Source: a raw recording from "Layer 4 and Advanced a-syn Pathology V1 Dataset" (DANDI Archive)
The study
Alpha-synuclein preformed fibrils, which seed Lewy-like aggregates, were injected into mouse primary visual cortex (V1), and neuronal calcium was imaged there in vivo: in layer 4 (Scnn1a-Cre:GCaMP8s mice, 3-6 months later) and at an advanced stage (Thy1-jRGECO1a mice, 11-13 months).

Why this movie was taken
To record V1 activity in live Thy1-jRGECO1a mouse 1181, 11 months after injection, in a visual stimulation run (labelled DG, read as drifting gratings). Stimulus times are not stored, and the file does not say whether this mouse got fibrils or was a control. Two-photon imaging of jRGECO1a, a red calcium indicator in excitatory neurons, brighter when they fire; it does not label aggregates. Left: fluorescence, fixed contrast. Right: rise above baseline (dF/F against each pixel's 30th percentile, 0 to +55%), same field; fine speckle is noise, embossed edges are tissue motion. The clip is 59.6 s, 150 frames, 0.4 s apart, from raw frames 749-1348 of 1500 (10 Hz), 4 averaged per frame, rigidly aligned, smoothed in time and space; brief events are blurred. Depth and scale not recorded.

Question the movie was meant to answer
Does fluorescence in this V1 field change over the minute, and if so where, when and for how long?

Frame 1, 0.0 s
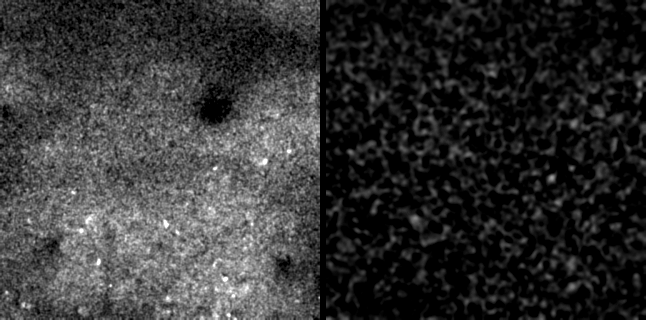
This is the primary visual cortex of a live mouse, where excitatory neurons carrying the Thy1 transgene make jRGECO1a. When such a neuron spikes, calcium enters through voltage-gated channels, binds the indicator and brightens it; once firing stops the signal falls quickly, with a half-decay of 0.11 to 0.18 s in Thy1-jRGECO1a lines [PMC6181368]. In healthy V1, drifting gratings drive neurons selectively for orientation and direction, so activity normally appears as scattered cells or as a shared rise in the neuropil, the mesh of dendrites and axons between them. The study asks whether seeded alpha-synuclein pathology alters this activity; this animal's treatment is unknown, and aggregates are not labelled.

At this moment the tissue looks close to baseline: the dF/F map holds only noise-like speckle, with no convincing active soma or process. Resting fluorescence comes mostly from diffuse neuropil, with few distinct cell bodies. The round, unlabelled gap is probably a blood vessel in cross-section, and the broad dim region along one edge may be shadowed by a vessel above. Small bright puncta are probably not firing cells, since they have no matching dF/F rise; autofluorescent lipofuscin, common in aged cortex, or jRGECO1a trapped in lysosomes, reported in these lines [PMC6181368], would both fit. With no stimulus record, this quiet cannot be assigned to a blank screen.

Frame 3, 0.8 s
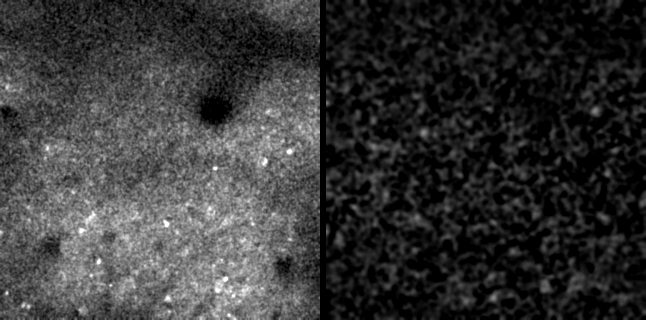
The excitatory network stays near baseline over these 0.8 s. The dF/F map still shows mostly speckle that rearranges from frame to frame, with no cell filling with signal and no shared neuropil rise, so there is no sign of a synchronous population response.

The one candidate is a small spot to the side of the large vessel gap, which is most distinct at 0.4 s and weaker by 0.8 s, over a small bright feature in the fluorescence. A brief calcium rise in a small soma or a dendrite crossing the plane could do this, but the rise is barely above the noise, and smoothing links neighbouring frames, so I would not call it firing.

Some puncta brighten while others fade, and small unlabelled gaps look clearer. A slight shift in focal depth, as from breathing or movement, could explain that without any calcium change, and could also produce the spot.

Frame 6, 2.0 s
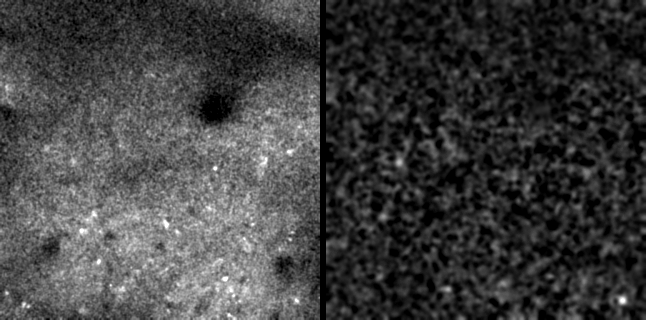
A small structure near the field edge, beyond the unlabelled gap closest to it, is now the best candidate for a local calcium rise. It is faint at 1.2 s, then compact and distinct at 1.6 and 2.0 s, where a matching punctum stands out in the fluorescence. Spiking in a small soma, or calcium entering a dendrite or bouton that crosses the plane, could do this. However, several other puncta dim or change shape over the same interval, so a bright, inactive granule drifting into focus fits as well. A jRGECO1a transient should decay within a second or so of firing ending, whereas a focal shift would persist or reverse with its neighbours.

A second, weaker spot across the field appears mainly at 2.0 s. The dF/F map also lifts slightly and diffusely then, perhaps the start of a shared neuropil rise, but this is close to the flicker between frames. The earlier spot beside the vessel has faded, which leaves it unconfirmed as firing.

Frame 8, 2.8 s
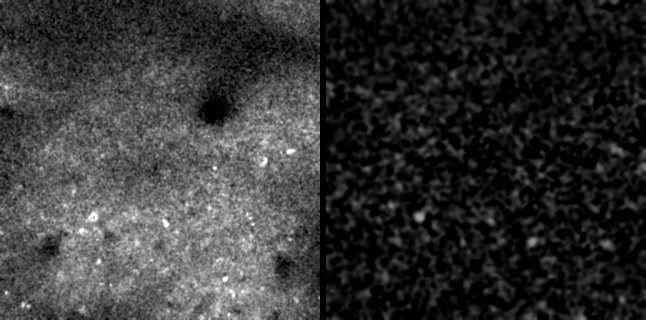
The neuropil completes a brief shared rise: the diffuse lift that began at 1.6 s is at its height through 2.0 and 2.4 s, about 7% above baseline and present in every part of the field including the shadowed region, then mostly gone at 2.8 s. Synaptic drive shared by many dendrites and axons could rise and end this quickly, since jRGECO1a clears within a fraction of a second, but a single small lift cannot be told from a depth shift.

The candidate near the field edge follows nearly the same course, fading by 2.4 s and lost by 2.8 s. That is quick enough for calcium being cleared after a brief burst, but its punctum vanishes from the fluorescence while neighbouring puncta also dim or change shape, which favours a bright structure leaving the focal plane. The weaker spot across the field lingers at 2.4 s, then fades too.

A new compact rise appears at 2.8 s over a punctum that was already bright and now looks like a small ring. A small soma with indicator around an unlabelled nucleus could look like this, as could a granule or swollen process coming into focus. With fainter spots changing elsewhere at the same time, a small depth shift is the likelier cause, and firing remains unproven.

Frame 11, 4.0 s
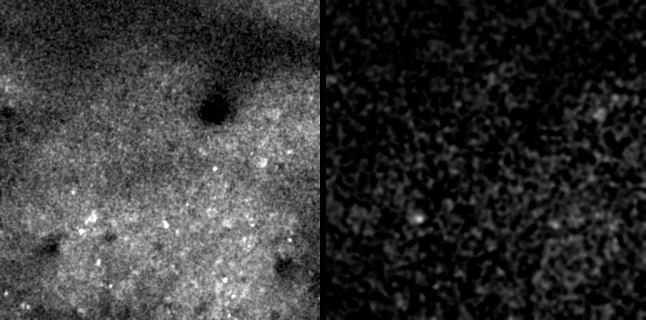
The neuropil on the side of the field beyond the vessel gap may be starting to rise together. The dF/F map is darkest across the field at 3.2 s, then lifts in this region at 3.6 s and more widely by 4.0 s, where a soft, soma-sized patch also appears with matching fluorescence. Shared synaptic drive raising calcium in many dendrites and axons could produce this, and its regional bias argues against simple whole-frame flicker. However, puncta there dim as the background brightens, so a tilt or depth shift is a real alternative. Persistence over the next second or two would help decide.

The ring-shaped structure stays raised throughout, strongest at 3.2 to 3.6 s and softer at 4.0 s, making it the most sustained local change so far. Its independence from the darkening around it fits calcium in a small soma or swollen process, but the ring becomes an irregular clump, so a granule passing through focus remains at least as likely.

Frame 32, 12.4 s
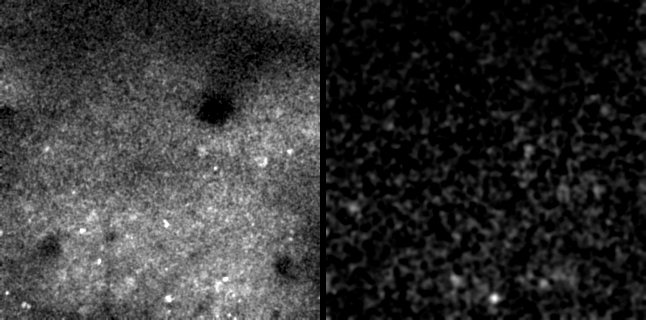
The neuropil rise that began beyond the vessel becomes field-wide and then ends, so shared drive to this cortex looks brief and repeated. It peaks around 5.6 s at about 6% above baseline, by then strongest in the shadowed region, is nearly gone by 6.8 s, and stays at its floor until 8.4 s. A weaker lift follows around 10.0 s, falls by 10.8 to 11.2 s, and another begins by 12.4 s, again led by the half of the field beyond the vessel. The crests near 2.2, 5.6 and 10.0 s lie roughly 4 s apart, which a cyclic stimulus or a slow network rhythm could give, although the swings are small and repeated shifts in depth could do it too.

Some compact sites follow this timing: the spot near the field edge seen at 2.0 s returns at 6.0 to 6.4 s, together with one toward the shadowed region. The ring-shaped structure instead stays raised until about 4.8 s and is flat by 8.4 s, which does not separate calcium clearance from a granule leaving focus.

The clearest local rise at the end is a compact spot near the field's far edge, faint at 12.0 s and strong at 12.4 s over a punctum that also brightens. A softer, roughly soma-sized patch rises nearby, close to where a spot was raised from 9.6 to 10.4 s. Firing in neighbouring cells is possible, but the vessel gaps also change shape and another punctum appears elsewhere, so tissue movement could explain both.

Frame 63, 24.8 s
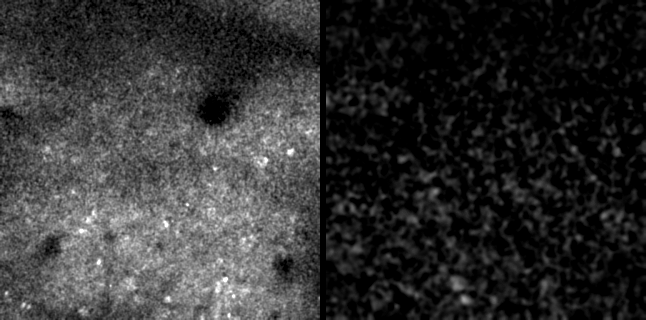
The neuropil goes through its longest shared rise so far, which is the main event of these 12 s. The dF/F lift led by the half beyond the vessel spreads to the whole field, shadowed region included, holds at 10 to 13% above baseline from 13.6 to 15.2 s with two crests, and is gone by 16.4 s. Drive lasting about 2 s, or two bursts in succession, would fit, because jRGECO1a clears too fast to hold the signal up by itself. Shorter field-wide lifts of about 7% follow at 18.0 and 22.4 s, with a smaller one at 20.4 s, so a beat near 4 s continues. No group of somata stands out. In other work V1 neuropil responds to gratings coherently over at least 200 µm and more reliably than nearby somata [PMC5519560], so absent somata do not rule out shared drive, but a small depth shift is not excluded.

Compact sites rise with the long lift near the field's edges. One in the half beyond the vessel brightens at 15.2 s and stays raised to 17.2 s, after the neuropil has returned to baseline, so it has its own cause, calcium entry or a change of focus. The site toward the shadowed region brightens again with the lift at 18.0 s, as it did at 6.0 s.

At 24.8 s the soft patch near the far edge is raised again, where it rose at 12.4 s, while its compact neighbour is dimmer. This return points to a real structure rather than noise. A compact spot at 23.6 to 24.0 s has faded by 24.8 s, too weak and brief to call firing.

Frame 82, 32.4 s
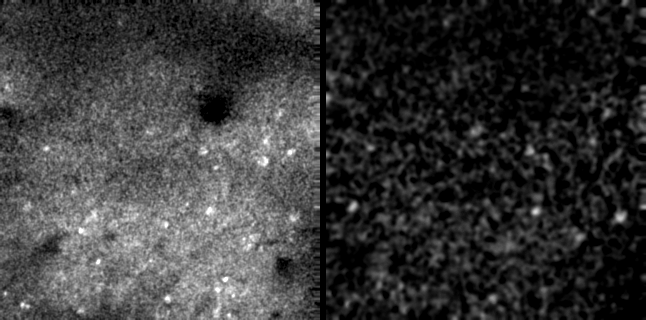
The neuropil keeps rising and falling as a whole, with field-wide lifts at 25.6 to 26.0 s (about 10% above baseline) and 30.0 s (about 12%), and a weaker one between them near 27.6 s. Shared drive returning about every 4 s fits the earlier crests at 18.0 and 22.4 s. At 30.0 s the lift is as high as at 14 to 15 s but much shorter: the dF/F map is dark at 28.8 s, lifts by 29.6 s, peaks around 30.0 s, and is back near its floor by 31.2 s. The shadowed region and the tissue beside the vessel rise by about 15%, somewhat more than the far half, while the vessel interior stays dark, which argues against stray light added evenly to the image. Still, there is no group of active somata, and a depth shift could produce the same pattern.

Compact structures follow two kinds of timing. The site toward the shadowed region rises with both large lifts, and one beside the vessel joins the second. Three others, in the mid-field and toward the field edge, rise between the lifts: they are up by 26.4 to 27.2 s and still raised at 28.8 s. The mid-field one drops out at 29.6 s, then returns and stays raised at varying strength to 32.4 s. Intermittent calcium in small somata or processes could do this, but their puncta also come and go in the fluorescence. With ragged field edges at 32.4 s suggesting movement, passage through focus remains likely for many of them.

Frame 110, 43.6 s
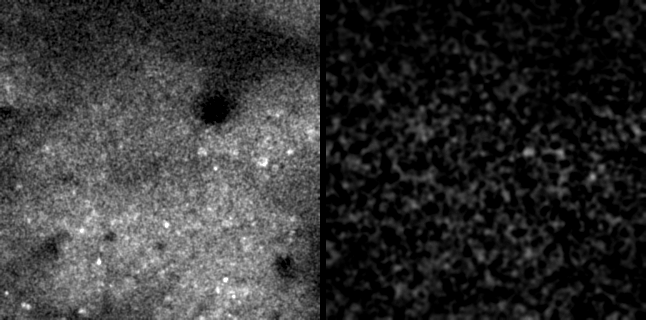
The neuropil makes its largest shared rise here, and the clearest sign of synchronous drive. The whole field climbs from 33.2 s to a peak at 34.0 s, 23 to 26% above baseline in every region, and is back by 35.2 s. Further lifts follow at 38.0 s (about 15%) and, after a slower climb, at 42.0 to 42.4 s (about 8%), so the crests stay 4 s apart. The shadowed region rises by the same fraction as bright tissue and the vessel stays dark, as expected if the tissue's own fluorescence changes rather than light leaking in. The brightest stable granules do not gain in step, which speaks against a change of laser power. The rise is fast for a change in blood volume; a depth shift tied to the same rhythm remains possible.

At 34.0 s several compact sites light up together across the mid-field and one field edge, the nearest thing yet to a group response. Others follow their own timing. The structure just beyond the vessel is strongly raised from 34.8 to 36.0 s, after the lift has fallen, and one toward the field edge is brightest around 36.4 s. The site toward the shadowed region rises with the 38.0 s lift, as does a spot near a ring-like bright clump beside the vessel; this clump is not the earlier ring. The spot is faint at 42.0 s, bright at 42.4 s and gone by 43.2 s. By 43.6 s the structure beyond the vessel is only weakly raised. Puncta still appear and vanish in step, so firing is not proven.

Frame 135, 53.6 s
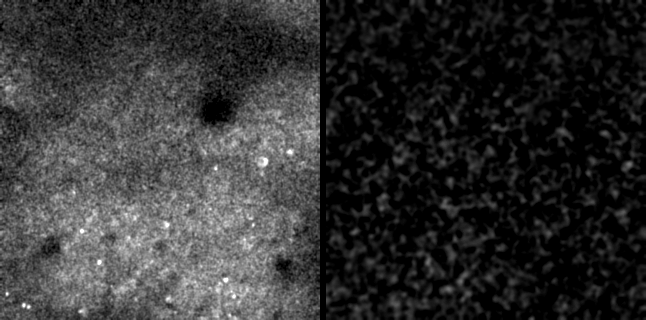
The structure just beyond the vessel rises clearly again and is a good candidate for repeated calcium entry. Flat at the field-wide peak near 50.0 s, it appears at 51.6 s, is as strong at 52.0 s as it was at 35.6 s, and is nearly gone by 52.8 s. A small soma or process firing briefly, in its own rhythm, would fit this timing, since its strong rises fall between the large neuropil lifts. However, its punctum also vanishes from the fluorescence, so repeated passage through focus is not excluded. A second compact site, in the mid-field on the other side of the vessel, flares just as strongly from 48.0 to 48.8 s while the neuropil is near baseline.

The neuropil keeps its beat, with shared lifts at 46.0 s (about 7%, climbing slowly from 44 s) and 50.0 s (about 8%, nearly twice as large in the shadowed region as in the far half), and a weaker one near 52.0 s. The 50.0 s lift is at its floor by 51.2 s. Again no group of somata joins in. The site toward the shadowed region and one beside the ring-like clump near the vessel rise with the 50.0 s lift, perhaps sharing its cause.

By 53.6 s the tissue is near baseline. The ring-like clump stays clearly visible without a dF/F rise, so its resting brightness does not mean firing.

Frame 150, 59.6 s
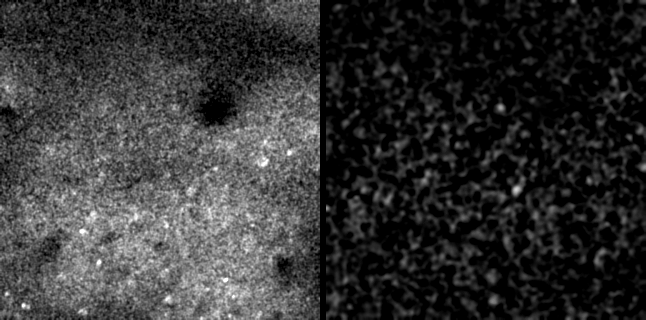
The structure just beyond the vessel, probably the one raised at 52.0 s, gives its longest rise. It builds from 55.6 s, is brightest at 56.8 to 57.2 s, about as bright as before, weakens by 57.6 s and is lost by 58.0 s. Repeated firing in a small soma or process could sum calcium this way, but the gradual build is slower than a single burst's onset and its punctum appears and vanishes in step, so slow passage through focus remains possible.

The neuropil rises on either side of this, at 54.4 s (about 7%) and again from 57.2 s to a peak around 58.0 s (about 11%), reaching its floor by 58.8 s. A compact mid-field spot joins the first lift and outlasts it to 55.2 s. Spots toward the shadowed region, beside the ring-like clump and at the far edge join the second, but no group of somata does, and the vessel outline grows ragged, which suggests movement. Two compact spots at 59.6 s are too brief to judge in a noisier final frame.

Over the minute, fluorescence changed as field-wide lifts of about one to three seconds returning roughly every 4 s, largest at 34.0 s, and as scattered local rises. So regular a beat points to cyclic drive, most likely the stimulus cycle, though with no stimulus times and possible focus shifts, none is proven neuronal firing.

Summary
In V1, spiking opens calcium channels, and jRGECO1a brightens in excitatory somata and neuropil until calcium is cleared. Here the neuropil rose and fell as a whole about every 4 s: crests came near 2.2, 5.6, 10.0, 14 to 15, 18.0, 22.4, 25.8, 30.0, 34.0, 38.0, 42.2, 46.0, 50.0, 54.4 and 58.0 s. Most were 3 to 15% above baseline and about 1 to 2 s long. The longest held 10 to 13% from 13.6 to 15.2 s; the largest reached about 24% at 34.0 s. Between them the tissue returned to baseline. The rises scaled with local fluorescence, shadowed region included, while stable bright granules did not gain in step, so stray light or laser power is unlikely.

Compact structures rose as well. A site toward the shadowed region rose with many lifts (6.0, 18.0, 26.0, 30.0, 38.0, 50.0 and 58.0 s among them), and several sites lit together at 34.0 s. Others kept their own time: a ring-shaped structure from 2.8 to about 4.8 s, a far-edge spot at 12.4 s, three sites between the lifts at 26.4 to 28.8 s, and a structure just beyond the vessel at 34.8 to 36.0, 52.0 and 55.6 to 57.6 s. Puncta often appeared and vanished in step, so movement in depth remains a strong alternative for the compact sites.

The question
Partly answered. Fluorescence does change: most of the field lifts for about one to three seconds roughly every 4 s, and compact sites rise for about 0.4 to 3 s. The frames at 13.6 to 15.2, 34.0 and 38.0 s show the shared lifts best; those at 2.8, 12.4, 35.6, 52.0 and 56.8 to 57.2 s show local rises. The edge rise in the kymograph at 33 to 34.8 s belongs to the largest lift. There was no sustained change over the minute. The timing suggests a response to a cyclic stimulus, but the movie does not establish firing, tuning or a response to gratings, because stimulus times are missing and focus may shift. With treatment unknown, it says nothing about an effect of fibrils.

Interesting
1. The neuropil lifts are rhythmic and probably follow the stimulus cycle. Their timing holds over all 15 cycles, with crests about 1 s after each multiple of 4 s from the start of the run. The same beat and phase appear in another grating run of this mouse and in grating runs of two other mice; a further mouse showed a weak beat at another phase. A spontaneous run of this mouse has only a weak 4 s component with uncertain phase. In other work V1 neuropil responds to gratings coherently over at least 200 µm and more reliably than somata [PMC5519560]. Confidence is moderate: movement or arousal locked to the stimulus, or equipment timed with the run, is not excluded, and some granules also vary at 4 s. Test: stimulus logs, a calcium-insensitive label, and imaging with the eye covered.

2. The structure just beyond the vessel reappears at the same place (12.8, 35.6, 43.6, 52.0 and about 57 s), its strong rises falling between neuropil lifts. It may be a small soma or process active repeatedly. A neighbouring ring-like clump stays similar at 12.4 and 43.6 s, suggesting the same focal plane. Return is likely; firing is uncertain. Test: fast volumetric imaging.

3. Many puncta keep their brightness without dF/F rises. Lysosomal jRGECO1a, which co-localises with LAMP-1 and responds less than its surroundings [PMC4846379], lipofuscin or swollen neurites could explain them; identity is uncertain. Test: emission spectra, then histology for LAMP1, neurites and phosphorylated alpha-synuclein, compared with controls.

